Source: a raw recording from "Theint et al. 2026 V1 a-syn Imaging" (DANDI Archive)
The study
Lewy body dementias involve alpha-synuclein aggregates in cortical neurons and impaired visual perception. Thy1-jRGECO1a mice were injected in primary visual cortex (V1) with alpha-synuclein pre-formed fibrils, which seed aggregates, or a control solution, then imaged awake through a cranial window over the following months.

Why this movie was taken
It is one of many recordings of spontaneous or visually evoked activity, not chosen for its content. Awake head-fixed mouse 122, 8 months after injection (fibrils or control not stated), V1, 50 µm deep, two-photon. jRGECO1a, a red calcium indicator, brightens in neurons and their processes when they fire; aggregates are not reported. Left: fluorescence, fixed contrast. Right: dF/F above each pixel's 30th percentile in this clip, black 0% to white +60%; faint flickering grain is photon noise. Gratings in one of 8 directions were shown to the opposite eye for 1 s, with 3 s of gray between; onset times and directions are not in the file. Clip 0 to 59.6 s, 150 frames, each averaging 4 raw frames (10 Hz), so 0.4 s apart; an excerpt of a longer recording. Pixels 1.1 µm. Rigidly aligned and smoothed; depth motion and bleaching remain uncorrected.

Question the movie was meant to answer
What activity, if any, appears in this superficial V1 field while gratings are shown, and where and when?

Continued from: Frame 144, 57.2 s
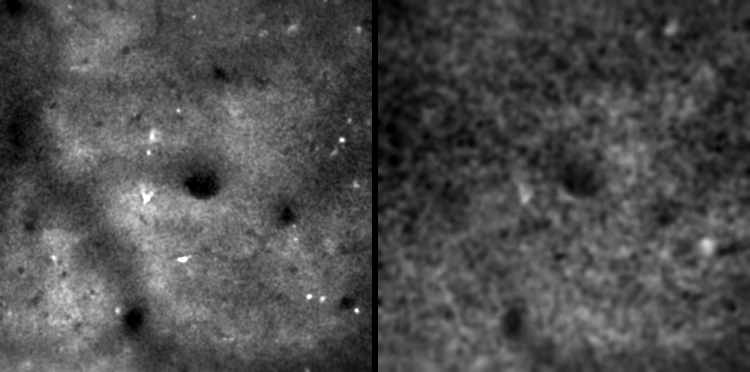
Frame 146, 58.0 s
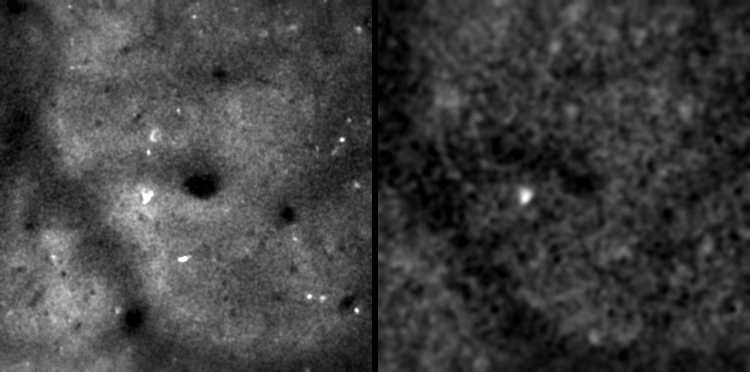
Layer 1 comes down from its field-wide activation in steps. At 57.6 s the neuropil has dimmed but still glows, most in the lower and right-hand tissue. By 58.0 s an uneven elevation of about 11% remains, including the lower-left tissue and parts of the upper field, with the least along the oblique vessel shadow. This stepwise fall is slower than the indicator's own decay, so shared input to tufts and axons is probably waning over this time rather than stopping at once. Capillary-like lines do not clearly sharpen, so returning focus need not add to it.

The compact spot above the lower-right vessel is gone by 57.6 s. It lasts one frame here, but the same place brightened at 33.2 to 34.0 s, so a small process or cell with brief calcium signals remains possible. The upper-edge element fades too.

The V-shaped structure instead strengthens and fills in as the neuropil falls, much as it became compact at 36.4 and 51.2 s. The tissue has shifted slightly, so a deposit coming into focus is a good explanation, but a calcium signal that outlasts the neuropil is not excluded.

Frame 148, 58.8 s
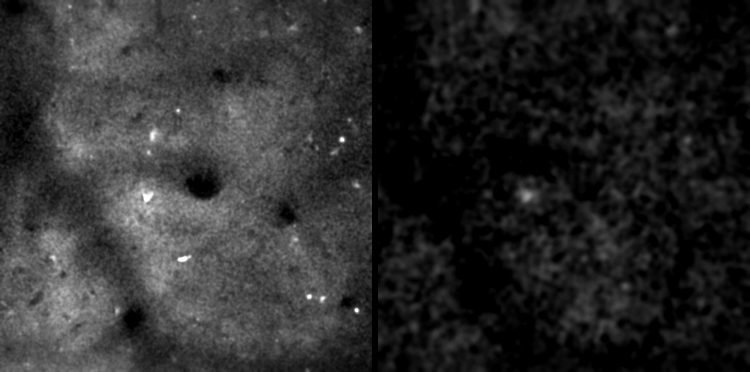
Layer 1 finishes coming down from its late field-wide activation and approaches another lull. By 58.4 s the neuropil has dimmed most along the left side and the oblique vessel shadow, while the right and lower tissue still glow weakly. By 58.8 s the upper and left tissue sits mostly near baseline, with a faint remnant below the central vessel and in the lower-left tissue. Counting from the 57.2 s peak, the fall takes about 1.6 s, several times longer than jRGECO1a needs to decay, so the input to tufts and axons probably wanes gradually here, unlike the one-step endings near 31.2 and 43.2 s. The lower tissue was also the last to fade at 34.8 and 48.0 s, perhaps because its processes receive longer or stronger drive.

The V-shaped structure stays compact but weakens, outlasting most of the neuropil. Its outline, and that of the puncta above it, still changes, so refocusing remains a good explanation, although this gradual fade would also suit a calcium signal. No other local element clearly stands out.

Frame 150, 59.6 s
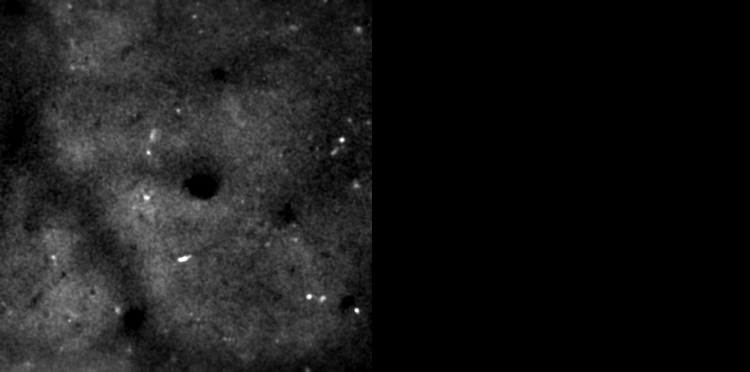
Layer 1 ends the clip in its deepest silence. The faint remnants in the lower tissue and the V-shaped structure are almost entirely gone by 59.2 s, when the whole field is about 15% below baseline, and by 59.6 s it is about 19% below. Isolated bright puncta keep their contrast while the diffuse glow falls, so a drop in excitation or collected light does not explain this, and fine structure changes little, so a depth shift cannot carry most of it. Calcium in tufts and axons across the field has probably fallen below its usual level as shared input stops, much as at 15.6, 30.0, 49.6 and 52.4 s; the baseline itself evidently includes some ongoing activity. Complete silence cannot be proven, because the indicator has no calcium-free reference here.

Over the minute, broad neuropil rises recur close to every 4.0 s, most peaking at the same point in the cycle, and a patch near the lower-right vessel follows the same period about 2 s out of step. Gratings are the likely drive, though onset times are missing and arousal probably scales the rises; the strong 57.2 s event falls off the rhythm.

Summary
Layer 1 of V1 holds the apical tuft dendrites of deeper pyramidal neurons and the axons that contact them. Their blended jRGECO1a signal, the neuropil, brightens when many processes receive input or fire together. Over the minute, this network alternated between broad, mostly weak rises and deep lulls. Rises peaked at 2.4, 6.8, 10.4, 14.4, 18.4, 22.0, 27.2, 30.8, 34.4, 38.8, 42.4, 46.4, 50.4 and 54.4 s, often favouring the left and lower tissue, with the strongest at 6.8, 10.4 and, off the rhythm, 57.2 s. Many ended within one 0.4 s step, which fits the fast decay of this indicator in Thy1 lines [PMC6181368]. At 15.6, 30.0, 49.6, 52.4 and 59.6 s the whole field fell 12 to 19% below baseline while isolated puncta kept their contrast, so these look like shared pauses in activity, not dimmer light. Depth motion was real near 7, 19.6 and 35 s but does not account for the field-wide swings. Several small, ring-shaped or compact elements followed their own timing.

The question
The movie largely answers where and when: broad neuropil rises about every 4.0 s, a regional rise near the lower-right vessel on the same period about 2 s out of step, and local signals near the upper edge (0.8 to 2.8, 5.2 to 6.4, 10.4 to 14.0, 40.0 to 41.6, 47.6 to 49.2, 55.6 to 56.8 s), the lower edge (6.8 to 9.6, 10.8 to 12.8 s) and the right-hand puncta. A period of 4.0 s fits better than its neighbours and is unlikely by chance (about 0.4%). Grating recordings from two other mice in this dataset also fit best at 4.0 s, while two recordings without gratings do not. Visual drive is therefore the likely cause of the repeated rises; in other work, V1 neuropil answers gratings more reliably than single cells and varies together across at least 200 µm [PMC5519560]. Without grating onsets or a behavioural record, response latency, direction tuning and the share due to arousal stay unknown. The movie cannot test an alpha-synuclein effect.

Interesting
1. Neuropil near the lower-right vessel rose near 0.8, 8.0, 12.8, 16.4, 20.8, 24.4, 28.8, 32.8 and 48.8 s, roughly 2 s after the broad rises, and skipped 36.4 and 40.4 s. It may respond to another part of each trial, such as grating offset, or receive direction-tuned or retinotopically distinct input. Confidence in the timing is moderate to good; the cause is a guess. Aligning repeated trials to grating onset and direction, with running and pupil recordings, would test this.

2. A ring about 10 µm wide near the upper edge was active at 0.8 to 2.8, 6.8 and 10.4 to 14.0 s, outlasting the neuropil. A second ring with a tapering process, near the right-hand puncta, lit up at 3.2, 30.8, 34.8, 38.8, 42.8 and 47.2 s, mostly 4 s apart. They could be small layer 1 cell bodies, unexpected because expression in these lines is mainly pyramidal [PMC6181368]. I am fairly confident that they carry calcium signals, since neighbouring structures stayed in view, but not of their identity. A z-stack and post-hoc staining for interneuron markers would help.

3. Isolated bright puncta kept a constant contrast while the neuropil swung by up to 20%, so they report little calcium. jRGECO1a is known to collect in lysosomes [PMC4846379, PMC6181368]; age-related lipofuscin is the alternative. The V-shaped structure is less clear, since its arms brightened at 36.0, 40.4, 48.4 and 58.0 s, partly with depth shifts. Spectral imaging, indicator-negative littermates and LAMP1 staining would distinguish these.

